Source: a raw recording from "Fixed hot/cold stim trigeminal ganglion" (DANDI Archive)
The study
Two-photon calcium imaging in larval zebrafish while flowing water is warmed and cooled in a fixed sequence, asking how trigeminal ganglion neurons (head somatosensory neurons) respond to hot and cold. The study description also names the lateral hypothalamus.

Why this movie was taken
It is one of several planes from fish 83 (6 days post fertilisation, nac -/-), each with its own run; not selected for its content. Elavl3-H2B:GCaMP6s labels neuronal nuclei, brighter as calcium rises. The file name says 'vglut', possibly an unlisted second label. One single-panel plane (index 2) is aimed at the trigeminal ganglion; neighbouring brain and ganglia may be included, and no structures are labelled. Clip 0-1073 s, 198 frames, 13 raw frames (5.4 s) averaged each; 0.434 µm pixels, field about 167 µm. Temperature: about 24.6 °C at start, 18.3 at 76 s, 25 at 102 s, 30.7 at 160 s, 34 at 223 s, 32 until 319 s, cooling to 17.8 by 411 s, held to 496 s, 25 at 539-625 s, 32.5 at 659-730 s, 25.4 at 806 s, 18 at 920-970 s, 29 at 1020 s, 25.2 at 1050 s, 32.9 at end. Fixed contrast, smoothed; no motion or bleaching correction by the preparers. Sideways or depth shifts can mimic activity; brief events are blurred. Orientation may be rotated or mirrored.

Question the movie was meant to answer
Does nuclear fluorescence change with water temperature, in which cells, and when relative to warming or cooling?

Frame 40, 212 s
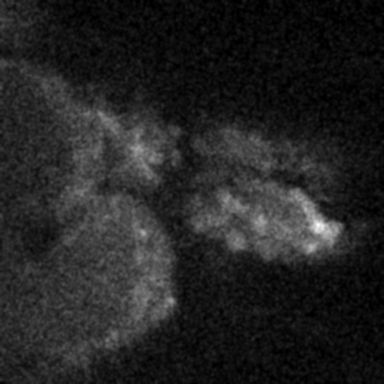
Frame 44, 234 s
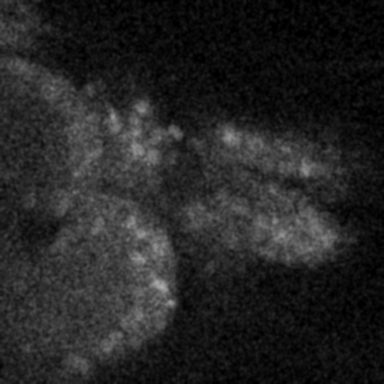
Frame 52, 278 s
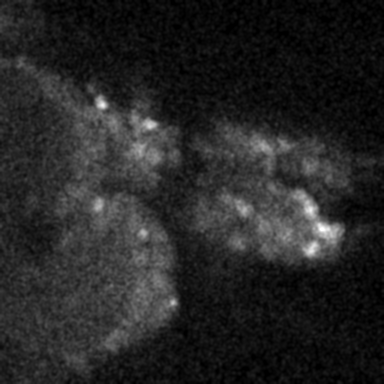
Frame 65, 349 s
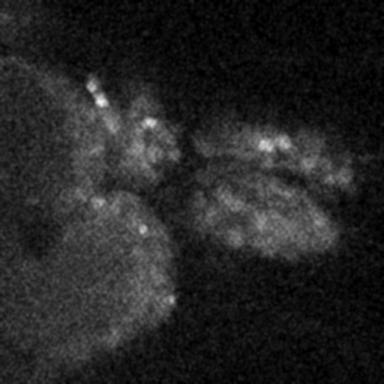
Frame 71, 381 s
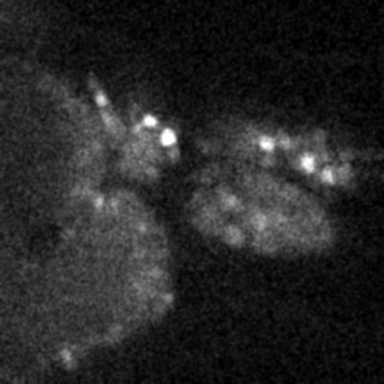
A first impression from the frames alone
Brief bursts grouped at one pole of the ganglion, only in heat, at onset and then irregularly. Seen: several nuclei at the same pole flare together at about 207-212, 278, 659-664, 708 and 719-724 s, all in water around 32 °C or above. They never do so in the cold, and they fade within one or two samples while the heat lasts. Some flares coincide with sideways jerks under a micrometre, too small to light many nuclei. Inference: these could be heat nociceptors with fast adaptation and repeated discharge, or touch or lateral-line afferents driven by struggles that heat provokes. The polar grouping suggests shared body-surface territory or shared modality.

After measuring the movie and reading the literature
Nerve cells flash together when water warms
In three larval zebrafish, a small group of sensory nerve cells beside the brain flashed together for a few seconds, in 22 of 25 large events in water above 28 °C and often as the head shifted slightly, so movement rather than heat itself may set it off.

What drives these bursts cannot be settled here: the recordings have no paralysis, tail tracking, ganglion marker or fast timing. That they happen is clear.

In the main movie, 5 large flares occur at the outer pole of the oval ganglion, all above 31.5 °C, in 3.5 of 18 minutes. Five of 8 pole peaks join at least 4 of the 5 flares; none of 10 in the rest of the oval joins more than 2. The ensemble rises to two to three times baseline while background, saturation and frame order are normal. Frame averaging cannot invent this, but 'together' means within 5.4 s. The small 249 s flare is a different, partial set.

The group recurs in 3 of 5 other movies and 3 of 3 fish; planes 4 and 5 of fish 83 show no clear group. The polar position is shown only in fish 83. Of 25 large events, 22 fall above 28 °C and 3 below; one more in fish 48, at 24.5 °C, was uncounted. So 'only in heat' should read 'mostly in warm water'. Masks in the other fish were built from warm events, which favours warm counts.

Movement is linked to the bursts, moderately. With drift removed and the ganglion masked, the brain is displaced more at bursts than at other frames above 28 °C (mean percentile 0.71, 22 events, none of 5,000 circular shifts as high), and on steady heat alone (14 events, p=0.0036). Hot-water jerks carry a burst in 17 of 24 cases. This favours touch or lateral line cells answering struggles that warmth provokes.

Several results speak against that. The link is absent during warming (8 events, p=0.25); jerks of equal size at 20-28 °C carry a burst in 4 of 28; 3 of 22 bursts have below-median motion; single-movie tests reach significance in 1 of 4. Shifts are at most about 0.3 µm. Heat afferents with fast adaptation therefore remain a serious rival, as does heat driving firing and movement separately. Against pure heat sensing, 14 of 25 events came at steady temperature, and fish 48 stayed silent on its second hot plateau but fired at 19.8 °C, with a wider set of cells.

The nearest paper opened, PMC10423815, shows touch responses in these neighbouring ganglia in paralysed larvae without a temperature series. What is left as new is repeated joint firing of one clustered group in warm water. The key heat paper could not be opened. Paralysis with fast imaging and a lateral line marker would decide.

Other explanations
1. Fast-adapting heat- or warming-activated afferents, about 33 %. For: bursts at fast warming in all three fish (10 of 25 at dT/dt above 0.08), no motion link at those bursts (p=0.25), and equal jerks in mild water mostly fail to trigger them (24 of 28). Heat could drive both firing and movement. Against: 14 of 25 on steady temperature, and threshold spread of 26.7 to 31.5 °C and above. Fish 48 fired nothing over 0.5 on its second plateau yet fired at 19.8 and 24.5 °C; its 76-81 s event, however, included a wider set of cells (r 0.34-0.72).
2. Stimulus-side flow or heater disturbance, about 10 %. For: 705 s carries a burst in three runs. Against: plateau coincidence not significant (p=0.145).
3. Spontaneous group activity enhanced by warmth, about 5 %. It does not predict the motion link.
4. Image artefact, about 2 %. Averaging 13 raw frames blurs brief events and can merge several discharges or make cells look simultaneous; so 'together' means within 5.4 s. Averaging, smoothing and fixed contrast cannot create repeated two- to three-fold rises in the same nuclei. Single-plane imaging can hide group members.

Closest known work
PMC10423815 (opened, passages), the nearest: two-photon GCaMP6s in larval zebrafish trigeminal and anterior lateral line ganglia, which lie close together. Same: ganglia, transient responses (to touch), strong spontaneous trigeminal peaks. Differs: paralysed fish, no temperature series, and no heat-linked group bursts in the passages read. What is left as new is the repeated joint firing of one clustered group in warm water.
PMC6947483 (opened, passages): fictive swimming suppresses many posterior lateral line synapses, with one hair-cell polarity less affected. It weighs against a simple lateral line version of the struggle account.
PMC12633415 (opened, passages): trpa1b+ trigeminal neurons imaged at 23-25 °C; 31.5 °C is mildly aversive at baseline, so heat-provoked movement is plausible.
PMC5985529 (Haesemeyer 2018, heat-evoked swimming): could not be opened, so not compared.

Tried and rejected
Whole-field phase correlation is pulled by bright pole cells and by cold cells switching off (frame 98); replaced by brain-only tiles. Displacement of the near half of the oval peaks at bursts but may be contaminated by cells lighting there; not relied on. Results against the motion account: absolute brain image change against bursts, r=0.12 in the main movie, not significant; per-movie displacement above 28 °C significant in 1 of 4 (p=0.004, 0.12, 0.05, 0.16), and residual blur in 1 of 4, fish 48; warming-only bursts p=0.25; mild-water jerks 4 of 28. Coincidence across runs p=0.145. Fish 45 before frame 67 was left out because of a baseline step near 290 s; small bumps there at 163, 282 and 309 s are uncounted. A check failed on a software argument.

